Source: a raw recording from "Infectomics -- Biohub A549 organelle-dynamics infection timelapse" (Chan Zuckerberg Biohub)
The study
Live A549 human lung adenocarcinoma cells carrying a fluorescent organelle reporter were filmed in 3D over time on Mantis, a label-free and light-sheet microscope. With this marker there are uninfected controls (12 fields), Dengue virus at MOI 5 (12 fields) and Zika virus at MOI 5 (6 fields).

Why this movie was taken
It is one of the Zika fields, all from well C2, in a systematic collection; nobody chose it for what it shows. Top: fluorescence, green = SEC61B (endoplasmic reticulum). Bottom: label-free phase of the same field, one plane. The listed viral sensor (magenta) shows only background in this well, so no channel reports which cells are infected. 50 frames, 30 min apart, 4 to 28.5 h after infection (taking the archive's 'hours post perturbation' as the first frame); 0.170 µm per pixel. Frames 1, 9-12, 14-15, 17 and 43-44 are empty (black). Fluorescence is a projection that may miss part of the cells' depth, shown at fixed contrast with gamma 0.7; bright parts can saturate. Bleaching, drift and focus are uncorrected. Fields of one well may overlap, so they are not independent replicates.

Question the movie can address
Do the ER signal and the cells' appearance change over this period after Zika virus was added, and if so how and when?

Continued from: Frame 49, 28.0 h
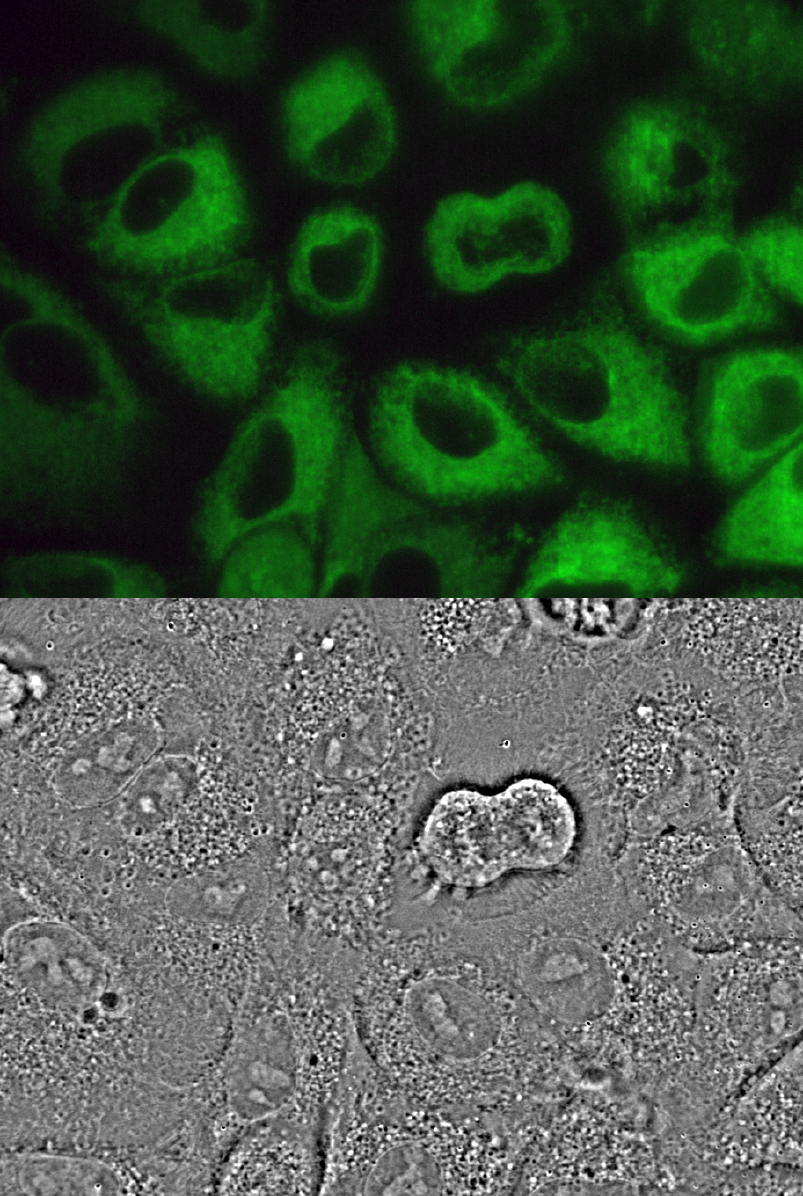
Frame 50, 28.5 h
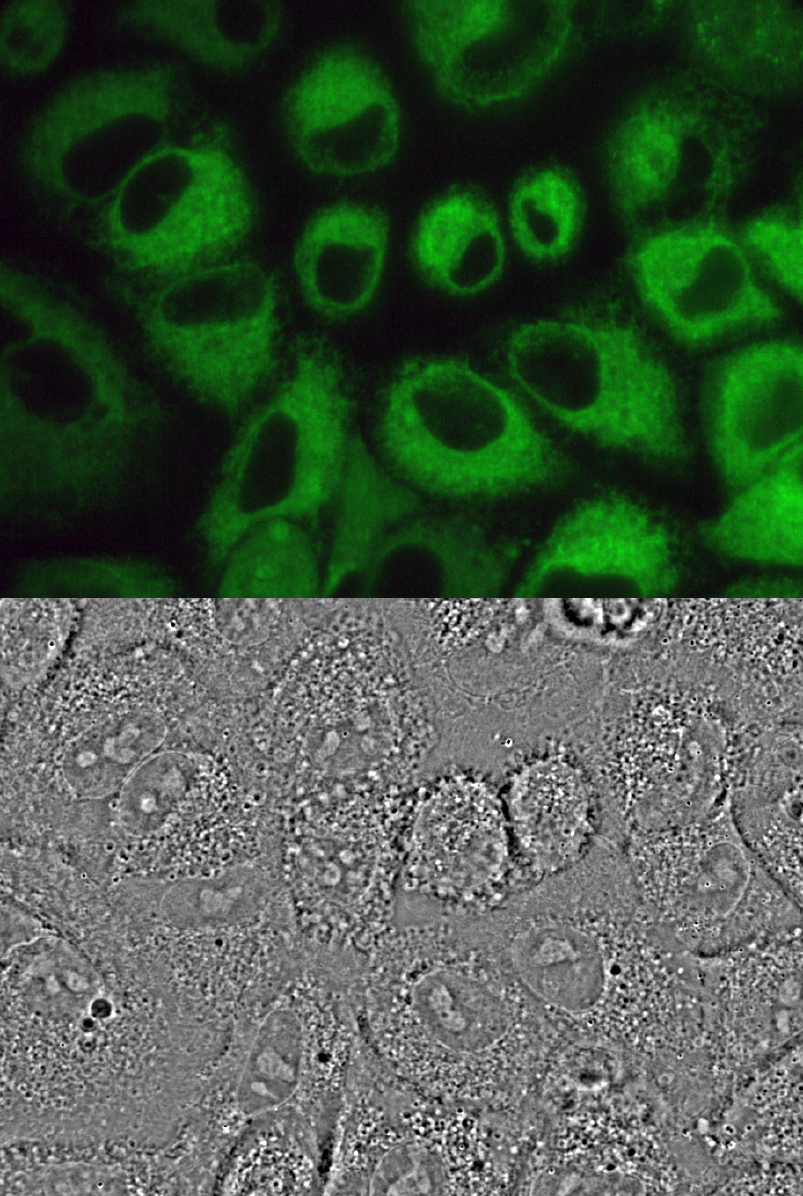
The furrowing cell completes division, confirming that it had passed anaphase and was not held at the spindle checkpoint. Two separate SEC61B-filled bodies replace the dumbbell, each with an ER-free nuclear hollow. The larger daughter already has a continuous rim, so its envelope has probably re-formed, while the smaller one's narrower, irregular hollow may be less expanded or cut at another height. Both lose the smooth, bright mitotic edge in phase and begin to flatten, meeting at a narrow cleft. ER is heaped on one side of the larger nucleus, as in earlier daughters, again showing that this asymmetry arises without needing Zika.

Other cells keep reticular ER and intact nuclei with phase-visible nucleoli, while the lumpy clump persists at the upper edge. Over 4.5 to 28.5 h, the clearest ER changes therefore follow division, spreading and one probable apoptosis, with no sustained field-wide remodelling. Whether Zika affected the dead cell remains open: infection was not reported. Single replication vesicles are too small to see here, but the large perinuclear ER clusters that Zika forms in other cells by about 28 to 32 h (PMC10754076) should be visible, and most cells in this field show none.

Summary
The A549 cells kept remodelling a continuous ER as they moved, spread and divided. SEC61B outlines each nuclear envelope, is densest beside the nucleus and thins into a peripheral network. From 4.5 to 7.5 h, cells crawled into open substrate behind ruffles, with most of their ER lagging behind the thin fronts. By 11.5 h the cells around the gap had re-spread, and by 17.0 h the gap was largely closed.

Mitosis rearranged the ER most strongly. Cells rounded, SEC61B filled the former nuclear area or surrounded a rimless space, and daughters regained ER-free nuclei and flattened within about an hour or two. Divisions appeared around 15.5-17 h, 18.5-21 h, 26-28 h and 27.5-28.5 h; another by 10.0 h was probable but unrecorded. One cell carried dense ER beside its nucleus from its entry at 5.5 h, tightened it between 11.5 and 16 h, and fragmented by 24.0 h, probably by apoptosis. Two more cells at the field edges turned lumpy (21.5-22.5 h and 26-28.5 h) and may also have died. At 28.5 h most cells were spread, with reticular ER and intact nuclei.

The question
The movie answers this partly. ER and cell appearance do change, but mostly cell by cell, through spreading, mitosis (15.5-21 h and 26-28.5 h) and one clear death (24.0 h). I see no sustained field-wide ER remodelling or cytopathic damage. The dim, blurred ER at 7.0, 17.0 and 22.5 h is not a response to Zika: three uninfected fields dim at the same times, as a shared focus shift would cause, and their brightest signal also falls over the day. In other cells Zika gathers ER into large perinuclear clusters, rising from about 16 h and present in most infected cells by 32 h (PMC10754076). Such clusters should be visible here, and most cells show none; slower infection in these cells, or few infected cells, could explain that. Whether Zika caused any change is not answered, because infection is unreported. Fragmenting cells also appear late in two other fields of this well, but one uninfected field holds similar clumps, and deaths were not counted systematically.

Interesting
1. Daughters heap ER against one side of a notched nucleus (16.5, 21.0 and 28.5 h), and the earlier notches relax. ER may crowd around the centrosome while the new nucleus is still soft. I am confident of the pattern but not the mechanism. Centrosome, lamin and microtubule markers in uninfected cells would test it, and show how easily it could be mistaken for a viral replication site.

2. The cell that died had carried a juxtanuclear ER patch beside a folded nucleus for about 18 h, starting earlier than Zika clusters usually form, while the spindle-shaped cell kept a similar focus from about 13 h to at least 26 h without dying. The patch is therefore a poor predictor of death. Infection-linked ER stress is possible, as is an old fold in a cell that died by chance; confidence in a link is low. Live dsRNA or NS3 reporters, an ER-stress reporter and a caspase sensor, compared with controls, would separate these.

3. A dim cell appears binucleate or deeply lobed, with a SEC61B strand between two nucleolus-containing compartments, from 7.0 h onward (clearest at 23.0 h). Uninfected fields contain cells with two nuclei too, so Zika need not be involved. Failed cytokinesis is possible; confidence is moderate for the shape and low for its origin. DNA and lamin imaging in 3D, with earlier lineage tracking, would decide.

